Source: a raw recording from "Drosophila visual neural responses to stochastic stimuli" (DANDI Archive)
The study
The authors image neurons of the motion-detection circuit in the optic lobe of living fruit flies by two-photon microscopy while the flies view visual stimuli. They alter ion channel expression in single cell types to ask how the timing of excitatory and inhibitory inputs relates to the speed tuning of motion detection.

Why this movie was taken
It is one of many recordings, here from a female control fly with no manipulation listed (Mi1_GC6f); other files show Mi1 with altered potassium channels. Mi1 neurons, excitatory medulla inputs to the light-edge motion detector T4, carry GCaMP6f, which brightens as calcium rises. One fluorescence panel, 930 nm excitation. The clip is an excerpt (raw frames 5689-6468 of 10105), 0 to 59.69 s, 4 raw frames averaged per shown frame (about 0.31 s each, using the stated 13 Hz; the series header says 3 Hz, taken as an error), so fast changes are blurred. Light smoothing, fixed contrast, enlarged 2x; the stored frames appear already motion-corrected, so jumps or black margins may occur. Bleaching is uncorrected. Scale, orientation and the stimulus during the clip are not recorded. Horizontal stripes or uniform background flicker are probably stray stimulus light. The clip was not chosen for its content and may be uneventful.

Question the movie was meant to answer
How does calcium in unmanipulated Mi1 neurons behave over time during a visual stimulation session?

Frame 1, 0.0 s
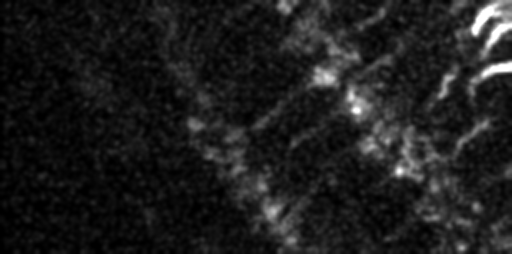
Mi1 neurons are columnar cells of the fly medulla, roughly one per column and so one per point in visual space. In other work, each sends a neurite through the layers with arbors in M1, M5 and M9-10 (PMC5991427). Light hyperpolarises the lamina neuron L1, which then releases less inhibitory glutamate, so Mi1 depolarises, calcium enters and its terminals release acetylcholine onto T4 dendrites in M10. T4 compares this excitation with differently timed inputs to detect moving light edges. Mi1's potassium channels help set how fast its voltage rises and falls; this unmanipulated fly gives the normal calcium time course for comparison.

Here the Mi1 arbors form two oblique bands of patchy varicosities, joined by thin, roughly parallel neurites as expected of repeated columns. A few much fainter patches lie beyond the dimmer band; they could be a third Mi1 layer out of focus or cell bodies, so without recorded orientation I cannot name the layers. More processes lie beyond the brighter band; the thickest, saturated ones could be neurite bundles or cell body fibres.

GCaMP6f is dim in most arbors, with a few brighter varicosities. One frame cannot separate local calcium from differences in expression, membrane density or focus, so whether these cells are responding or at rest is still open.

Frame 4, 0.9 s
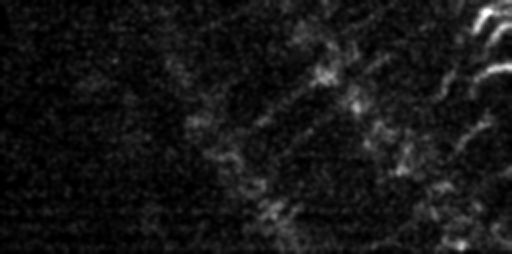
The Mi1 arbors lose GCaMP6f signal together, in both layers. They stay fairly bright until about 0.6 s, then most varicosities dim by 0.9 s, and so do several of the neurites joining the layers. If this is calcium, Mi1 cells across many columns became less depolarised at once. The stray light in the background, striped from 0.3 s, shows no lasting fall, so a darkening of the whole screen is not evident. The decay of a transient response fits better: in other work Mi1 calcium peaks at light onset and sinks to a plateau within about 2 s (PMC6845231), as inhibition returns. That inhibition includes glutamate acting through GluClα and GABA acting through Rdl, and loss of GluClα in Mi1 alone does not abolish the light response (PMC6845231). A few hundred milliseconds is too quick for bleaching to be likely.

A small axial shift of the brain could look similar, and one varicosity near the band's far end brightens against the trend. The other arbors dim with their arrangement largely kept, however, which favours calcium. Signal returning in the same arbors would strengthen that reading.

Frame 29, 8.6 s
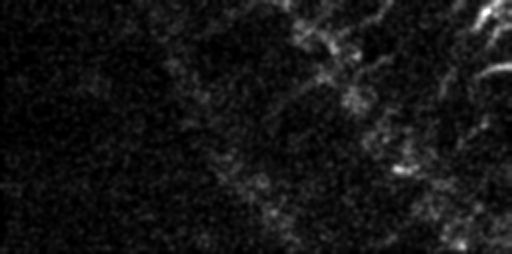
The Mi1 arbors keep losing GCaMP6f signal in both layers to about 3.1 s, stay low with small bumps until 4.9 s, then regain it unevenly by 8.0 to 8.6 s. The recovery rules out bleaching as the main cause. It follows a change in the stray light, from fine stripes with a steady mean to a background that changes brightness from one 0.3 s frame to the next, beginning near 4.6 s. The likeliest reading is that the stimulus switched, and that Mi1 calcium first settled after one kind of stimulus and was then driven by another.

The columns do not share this equally. Arbors at one end of the brighter band outshine their 0.9 s level and show crisp neurites, mid-band arbors roughly regain it, and the dimmer layer stays weaker. Columns viewing different parts of the screen could differ in this way. The brain shifting through the focal plane is the rival, but varicosities within each part keep nearly the same arrangement through the low and the recovery, which makes a large shift less likely.

The varicosity that stands out mid-band at 8.6 s has been brightening for about half a second, so it is a persisting structure whose calcium probably rose.

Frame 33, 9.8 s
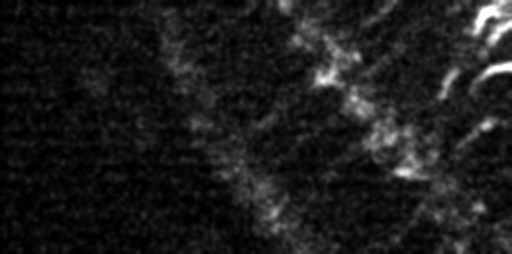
Mi1 arbors in both layers brighten together in one step between 9.5 and 9.8 s, after about a second of lower, fluctuating signal. This is the best candidate so far for a shared calcium rise: mid-band and dimmer-layer arbors gain about 1.7 to 1.9 fold in one frame, and the thick processes about 1.5 fold. Fine background stripes return at 9.5 s while the mean stray light does not rise, so the stimulus probably switched rather than simply brightened. If it raised light for many columns, L1 would release less glutamate, Mi1 would depolarise and voltage-gated channels would admit calcium. A rise within about 0.3 s suits GCaMP6f.

Most varicosities in the brighter band keep their places as they brighten, and the thick processes beyond it brighten along the same paths, as a calcium rise throughout the cells predicts. Arbors at one end of the band do not join. Their columns may view a part of the stimulus that had not yet changed for them, although a slight tilt of the focal plane could also spare them.

The varicosity bright at 8.6 s dims in place and brightens again. A decay with shapes unchanged would strengthen the response reading.

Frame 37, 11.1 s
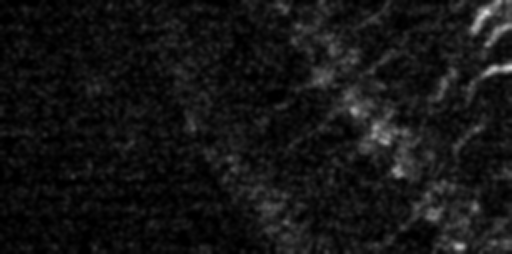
The Mi1 arbors do not hold the 9.8 s rise: GCaMP6f signal falls in both layers by 10.2 s, partly returns at 10.5 s, then fades again by 11.1 s, most clearly in the dimmer layer and at the end of the brighter band that had led. A transient Mi1 response would decay like this as inhibition returns, and columns seeing light change at different moments could produce the second bump.

The thick processes beyond the brighter band dim, recover and dim with the arbors, along nearly the same paths. They are even brighter at 10.5 s than at 9.8 s, so the rebound is shared by neurites and arbors, as depolarisation spreading through the cells would allow.

The decay is uneven. Some arbors toward the opposite end of the brighter band outshine their 9.8 s level at 11.1 s, and one mid-band cluster stays bright while its neighbours dim. Columns may be responding in turn. Of the frames so far this is where the mid-band arrangement changes most, however, so a small focal change could contribute too.

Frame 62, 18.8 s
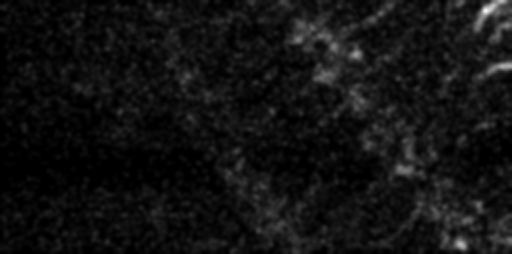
Mi1 arbors at one end of the brighter band respond late. They brighten strongly at 12.3 to 12.9 s, about 3 s after the 9.8 s rise that they did not join, while mid-band arbors are already fading, and they fall again by 13.2 s. Calcium rising in turn along the band is what columns viewing different points would show if the stimulus reached them at different times.

Both layers and the thick processes then sink to a low near 15.4 to 15.7 s. The fine stripes give way to broad bands by 14.8 s, and the background begins to vary from frame to frame, as it did after 4.6 s. Mi1 calcium therefore probably settles as the striped epoch ends, and the new epoch drives it only weakly.

A modest shared rise does follow. One mid-band varicosity brightens at 16.3 s, a frame before the rest, then both layers and the thick processes join at 16.6 to 16.9 s and fade by 17.2 s. The early varicosity could be one column's calcium entry. By 18.8 s arbors at the other end of the band are brighter than at 11.1 s, as they also became after 4.6 s, so this looks more like a property of those columns than focal drift.

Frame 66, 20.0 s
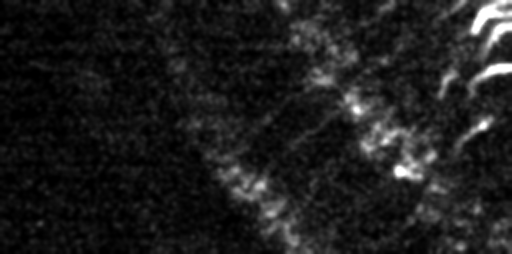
Mi1 arbors in both layers brighten together over about 0.6 s, after a dip to a low at 19.1 to 19.4 s. This is a much stronger shared calcium rise than the 9.8 s step. Mid-band varicosities, the dimmer layer and the thick processes beyond the brighter band reach about four times their 19.4 s signal by 20.0 s, mostly in place, and arbors at the two ends of the band gain less, roughly 1.6 to 2 fold. Fine background stripes return at 19.7 s, as they did around the 9.5 to 9.8 s rise. If they are stray stimulus light, the same kind of epoch recurred after 10 s and again depolarised Mi1 across many columns, with L1's inhibition lifted. Two coincidences are suggestive, not proof.

Only calcium easily explains a fourfold change with the arrangement of varicosities kept; a focal shift of that effect should bring different structures into view. One varicosity at the band's end is dimmer than at 18.8 s, and arbors there lag, as they did after 9.8 s. Processes that seem to lengthen as they brighten are probably dim stretches rising above background.

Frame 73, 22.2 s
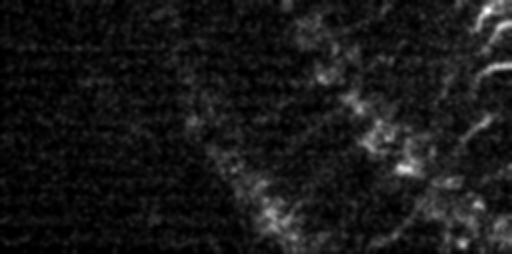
The Mi1 arbors carry the 20.0 s rise a little further, then lose it over about 1.5 s. GCaMP6f peaks mid-band in the brighter layer at 20.3 to 20.6 s, where a looped branch stands out beside the brightest varicosity. The loop and varicosity then fade in place to 22.2 s, with a small rebound at 21.8 s. A transient that fades with its shape kept is what a calcium response should look like: Mi1 depolarises, calcium enters, then inhibition returns or the response adapts while pumps clear calcium. In other work Mi1 calcium likewise falls from a peak toward a plateau within about 2 s of light onset (PMC6845231).

The thick processes beyond the band peak, fade and rebound with the arbors. Arbors at the band's end behave differently: they are still rising as the middle fades, stay high from 20.9 to 21.8 s, and a neurite beside them becomes clear. The same late rise came there about 3 s after the 9.8 s step. With the fine pattern of varicosities preserved, columns viewing different parts of a repeated stimulus explain this delay better than tilt, though tilt locked to the stimulus is not excluded.

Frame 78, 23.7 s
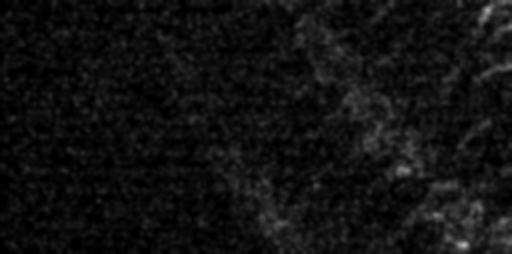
Mi1 arbors across both layers, including those at the end of the brighter band that had risen late, now lose GCaMP6f signal together. The decline is gradual over about 1.5 s rather than a step: mid-band signal roughly halves between 22.2 and 23.7 s, with a slight rebound in the dimmer layer at 23.4 s. The fine stripes persist and the mean stray light does not fall, so a darkening of the whole screen is not evident. Adaptation, or inhibition returning while the stimulus continues, would lower calcium entry gradually and fits better. In other work GABAergic feedback from C2 reduces the gain of Mi1 and sharpens its timing (PMC13211874), so it is one candidate for this waning.

The brightest mid-band varicosity dims in place, as calcium loss predicts, and the thick processes beyond the band and the neurite at the band's end fade with the arbors they belong beside. The arrangement of varicosities stays nearly the same, so a uniform axial shift is a weaker explanation for the loss.

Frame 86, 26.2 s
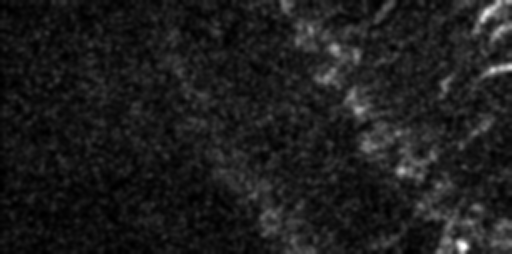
Mi1 arbors recover from the 23.7 s low in both layers, and GCaMP6f peaks at 24.6 s, just as the fine stripes give way to a background that changes brightness from frame to frame. Such a change of stimulus could briefly withdraw L1's glutamatergic inhibition, so that Mi1 depolarises and calcium enters. The rise does not last: mid-band varicosities and the dimmer layer lose a similar fraction of their signal by 24.9 to 25.8 s.

By 26.2 s the whole background is bright with stray light, and mid-band arbors, arbors at the far end of the band and the thick processes are rising again. The dimmer layer looks faint against this haze, but it keeps about the same ratio to the mid-band arbors as at 24.6 s, so the layers do not truly part. Arbors at the opposite end of the band do differ: they climb steadily from 24.3 s while the middle sags. Those columns have brightened in each fluctuating epoch so far, which favours a repeatable difference between columns over drifting focus.

Stripes filled the 19.7 to 24.3 s epoch, including its low, so they mark the epoch and not the moment of Mi1 excitation.

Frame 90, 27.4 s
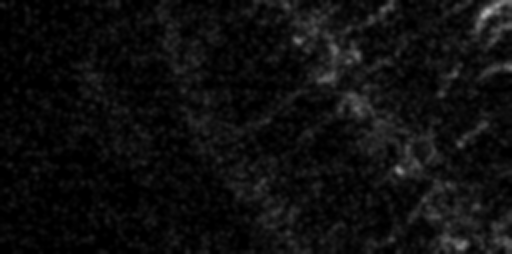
Mi1 calcium probably follows a flash of light here. The background is at its brightest so far at 26.2 s; one frame later, at 26.5 s, arbors in both layers and the thick processes reach their peak although the stray light has already dropped, so added light is not simply leaking into the image. The stray light then sinks steadily to a low at 27.4 s, and the arbors dim with it. Both layers lose signal from 26.8 s, and by 27.4 s each is down to little more than half its peak. This is the sequence expected of an ON cell: L1's inhibition lifts, Mi1 depolarises and admits calcium, then inhibition returns as light falls and pumps clear the calcium. A fall within about a second suits the indicator.

At 27.4 s a long, thin neurite between the layers and a ring-like branch beside the brightest varicosity are easy to see, because the background haze has gone. The neurite itself is no brighter than before and the varicosities keep their arrangement, so no focal shift is needed to explain the fall.

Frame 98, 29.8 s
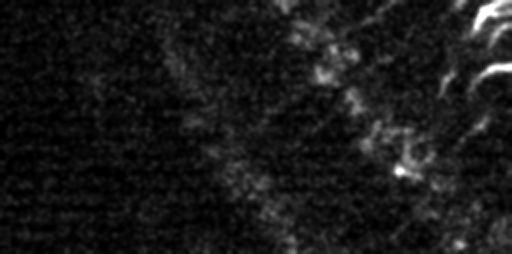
Mi1 arbors in both layers stay at low GCaMP6f signal for about two seconds, then brighten together between 29.5 and 29.8 s. The brightest mid-band varicosity and the ring-like branch beside it were both visible at 27.4 s and now shine brighter in nearly the same form. The thick processes beyond the band stay traceable but dim to 29.5 s, then more than double along similar paths. Brightening of recognisable structures suits Mi1 depolarisation and calcium entry as L1's inhibition lifts.

Timing helps too: comparable rises came near 9.8 and 20.0 s, again as fine background stripes returned. The stripes have come in blocks of about 5 s, alternating with blocks of fluctuating light, so the stimulus probably repeats about every 10 s and the start of each striped block drives Mi1.

Arbors at the band's end barely brighten, as at the two earlier onsets, after which they rose late. That repetition points to columns with their own timing. Movement locked to the stimulus could in principle recur on this schedule, but the tissue shifts little here and the varicosities keep their arrangement.

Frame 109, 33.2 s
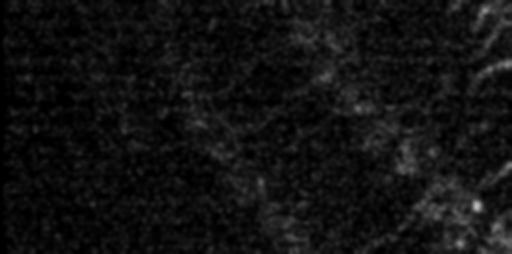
Mi1 arbors carry the 29.8 s rise to a peak at 30.2 s, hold part of it for about a second, then lose GCaMP6f signal gradually to a low at 33.2 s. The dimmer layer rises with the brighter band and reaches nearly its maximum at 30.2 s too; only one stretch of it keeps brightening to about 30.8 s. Voltage should spread through a single Mi1 cell far faster than this, so that stretch probably belongs to other columns.

The brightest mid-band varicosity and its branch fade largely in place from 31.4 s. This fits calcium being cleared while entry wanes, through adaptation or returning inhibition, since the stripes and mean stray light continue.

Arbors at the band's end again rise late. A varicosity there is clear by 31.1 s and brightest at 32.3 s, almost 3 s after the onset, then fades more slowly than the rest, still standing out at 33.2 s. The same delayed rise followed the 9.8 and 20.0 s onsets, so these columns probably see the stimulus later. The black margin at 32.9 to 33.2 s shows a small sideways correction, which shifts the view without by itself dimming the arbors.

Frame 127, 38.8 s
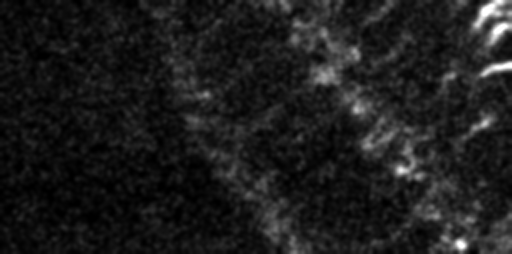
Mi1 arbors stay at low GCaMP6f signal until about 36.3 s, while the stripes end near 34.5 s and the background starts to fluctuate. They then brighten in two separate events. At 36.6 s both layers and the thick processes rise together, on a frame when the stray light is bright, and by 37.2 s they are low again after the light has dropped. Signal then creeps up and jumps at 38.8 s, one frame after the stray light brightens, when the dimmer layer clearly joins and the thick processes approach saturation. Calcium following light in this way is the behaviour of an ON cell: as L1's inhibition lifts, Mi1 depolarises and calcium enters.

The brightest mid-band varicosity keeps its place through both events, and the arrangement of its neighbours barely changes. The bright varicosity at the band's end fades by 34.2 s, completing its late response, and another there flares at 36.6 and 38.8 s with the rest.

The 38.8 s rise comes while the background still fluctuates and carries no clear stripes, so it belongs to this light-driven epoch and is not evidence for the ten-second schedule.

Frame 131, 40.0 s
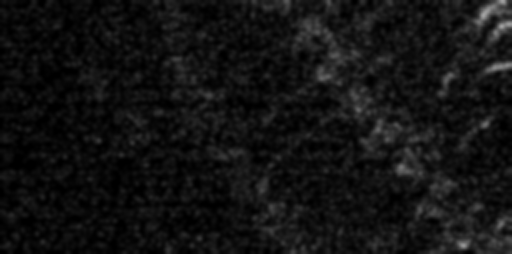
Mi1 arbors hold most of their GCaMP6f signal until 39.4 s, when the stray light is at its brightest so far, then lose it in both layers by 40.0 s as that light drops. The dimmer layer has almost disappeared and the thick processes fall from near saturation along similar paths. As light falls, L1 releases more glutamate, Mi1 hyperpolarises, and pumps clear calcium as entry drops; about 0.6 s suits the indicator.

The bright varicosity at the band's end dims by 39.1 s, before the shared fall, so its column probably follows its own part of the stimulus. The thin neurites between the layers become easier to see as the haze drops, but they are no brighter than before, and the mid-band varicosities keep their arrangement. A change of focus is therefore not needed.

Fine stripes return at 39.7 s, on the ten-second schedule, but this time no Mi1 rise comes with them. The preceding flash had already raised Mi1 calcium, so its decay may hide or suppress the usual response, or this striped block may have a different content. Stripe onset thus does not always excite these cells.

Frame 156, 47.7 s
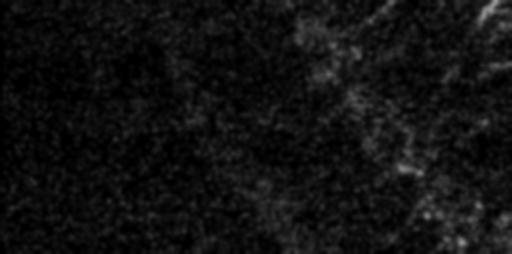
Mi1 arbors stay weak through the rest of the striped block. GCaMP6f falls to a low at 41.2 to 41.5 s, rises slightly at 42.5 s, mainly in the thick processes, and is low again by 43.7 to 44.3 s. The late rise at the band's end that followed earlier onsets is also missing. These columns were therefore hardly driven by this block, either because its stimulus differed or because they were still suppressed after the 39.4 s flash.

Once the background begins to fluctuate, near 44.6 s, the arbors recover. A bright frame at 45.8 s is followed at 46.2 s by a shared rise in both layers and the thick processes, held in part to 46.8 s and fading by 47.7 s as the light falls. This fits Mi1 calcium following light, with L1's inhibition lifting and returning.

Arbors at one end of the brighter band gain most, and a thin oblique process just beyond them becomes clear from 45.2 s and remains at 47.7 s. The same process was visible with those arbors in earlier bright phases, so it is probably their neurite sharing their calcium rise and not a sign of a new focal plane.

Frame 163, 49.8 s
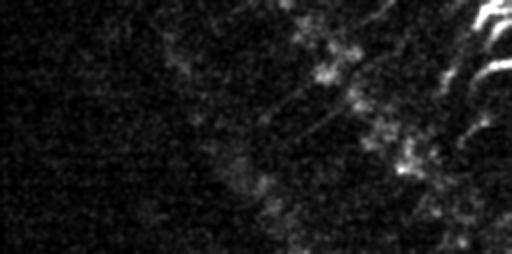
Mi1 arbors brighten twice. The first rise follows a bright frame of stray light at 48.3 s: GCaMP6f climbs in both layers from 48.0 s to a peak at 48.6 s, when the light is already low, then falls by 48.9 to 49.5 s. Mi1 calcium following a light flash with a lag of about one frame, as L1's inhibition lifts and returns, explains this well.

The second rise, a step at 49.8 s, comes as the fine stripes return at 49.5 s with no lasting rise in the mean stray light. Mid-band varicosities brighten mostly in place, and the thick processes beyond the band go from dim to near saturation along similar paths. Two connecting neurites become crisp as the arbors brighten, as a calcium rise throughout the cells predicts. Its timing fits the roughly ten-second schedule after 9.8, 20.0 and 29.8 s, making 39.7 s look like the exception.

The brighter band exceeds its 48.6 s level, but the dimmer layer has not yet caught up, and arbors at the band's end have not risen. Both were slower at earlier onsets too, the band's end by seconds, so columns with different timing are a better explanation than a shift of focus.

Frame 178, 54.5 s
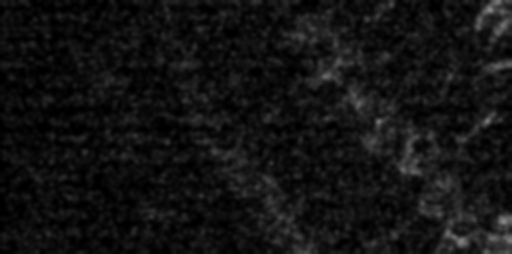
Mi1 arbors carry the 49.8 s rise to a shared GCaMP6f peak at 50.2 to 50.5 s. The dimmer layer, patchy at 49.8 s, joins with distinct varicosities, and the brightest mid-band varicosity gains in place. The fall has two stages: mid-band arbors drop to about 70 percent of the peak by 50.8 s, hold there for about a second, then fall again at 52.0 s. A transient calcium peak settling to a plateau is the known form of the Mi1 response to light onset (PMC6845231); the second drop could be adaptation, returning inhibition or a change in the stimulus.

The thick processes beyond the band dim to 52.9 s, rebound at 53.5 to 53.8 s and dim again by 54.5 s along recognisable paths, with both layers following.

Arbors at the band's end rise late once more, peaking at 52.3 to 52.6 s and again at 53.8 s, and a neurite beside them brightens with them. The same delay of about 2 to 3 s followed the onsets near 9.8, 20.0 and 29.8 s, with the arrangement of varicosities kept each time. This is good evidence for columns responding in a fixed order within a repeated stimulus.

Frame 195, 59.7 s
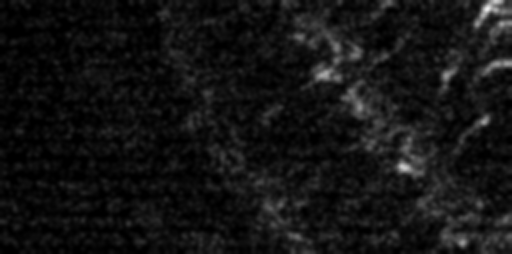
Mi1 arbors rise and fall with the returning fluctuating light, then brighten modestly at the end. As the stripes stop at 54.8 s, both layers gain in a brief peak at 55.1 s. The brighter band stays moderately high to 57.2 s, while the dimmer layer settles sooner. After the stray light sinks to a low at 57.5 to 57.8 s, all arbors and the thick processes drop together, as an ON cell's calcium would when L1's inhibition returns. The neurites between the layers show against the darker background near 57.2 s but are not unusually bright, so they do not point to focus.

A flash of stray light at 59.1 s is followed at 59.4 s by a gain in the brighter band and the thick processes, before the fine stripes return at 59.7 s. The final rise is therefore partly a response to that flash. It is only about 1.3 fold mid-band, far weaker than the stripe-onset rise at 49.8 to 50.2 s, and the clip ends before a full response could develop. The dimmer layer gains less and the varicosity at the band's end dims.

Mi1 calcium thus follows the light in this epoch, but the stimulus itself remains unrecorded.

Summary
Mi1 neurons relay light increments to T4. In other work, light reduces glutamate release from L1, which relieves inhibition; Mi1 then depolarises, admits calcium and releases acetylcholine, with GABAergic inhibition also shaping the response (PMC6845231). Here Mi1 arbors in two layers, with neurites between them, repeatedly gained and lost GCaMP6f signal as the stray light alternated between about 5 s of fine stripes and about 5 s of frame-to-frame brightness fluctuation. Striped blocks beginning near 9.5, 19.7, 29.5 and 49.5 s brought shared rises of about two to four fold within 0.3 to 0.9 s, which then decayed over one to three seconds; the block at 39.7 s brought none, and the clip ends just as another begins. Arbors at one end of the brighter band peaked about 2 to 3 s after each effective onset, later than the middle. In the fluctuating blocks the arbors followed the light, with signal rising within about 0.3 s of bright frames and falling after dark ones. The varicosities largely kept their arrangement throughout, the two layers changed together, and the dimmer layer regained its starting brightness near 20.3 s, so neither large focal drift nor bleaching dominates.

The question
Largely yes for direction, partly for timing. Calcium in unmanipulated Mi1 behaved as an ON signal: in the fluctuating blocks the contrast of the arbors correlated with stray light one 0.3 s frame earlier or in the same frame (about 0.4 to 0.6), including in both layers and the thick processes, and dark frames lowered it by roughly 15 to 20 percent. Light leaking into the image would not add arbor contrast or peak a frame late. Two other control flies showed the same alternation and the same lag (0.55 and 0.65), although in one of them the arbors were quieter in striped blocks, so the response to stripes depends on the fly or on where its columns look. Stripe-onset responses were transient, with a lower phase afterwards, as Mi1 calcium is known to be. The limits are that stray light only probably reports the stimulus, whose pattern is unrecorded; that 0.3 s frames blur true kinetics; and that without a calcium-insensitive marker small focal changes, most possible at 11.1 to 12.6 s, cannot be excluded.

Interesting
1. Columns at one end of the brighter band respond 2 to 3 s later than mid-band columns, with a similar time course after four onsets. The stimulus may contain motion or local changes that reach these columns later, although stimulus-locked tilt remains possible. Confidence is moderate. Test: map each column's receptive field with small spots, then replay the stimulus with its record aligned.

2. The striped block at 39.7 s evoked almost no response, early or late, after a strong flash at 39.4 s. Mi1 may have been suppressed by recent light through adaptation or feedback inhibition such as that from C2 (PMC13211874), or the stimulus may have differed. Confidence is low. Test: vary light in the second before onset, with and without C2 silenced.

3. Arbors at the other end of the band brighten most in the fluctuating blocks, while mid-band and dimmer-layer arbors respond most to stripe onset. Columns may differ in what they see or in their surround inhibition. Confidence is low to moderate. Test: compare full-field and local flicker in the same columns, with a red structural marker to exclude focus.

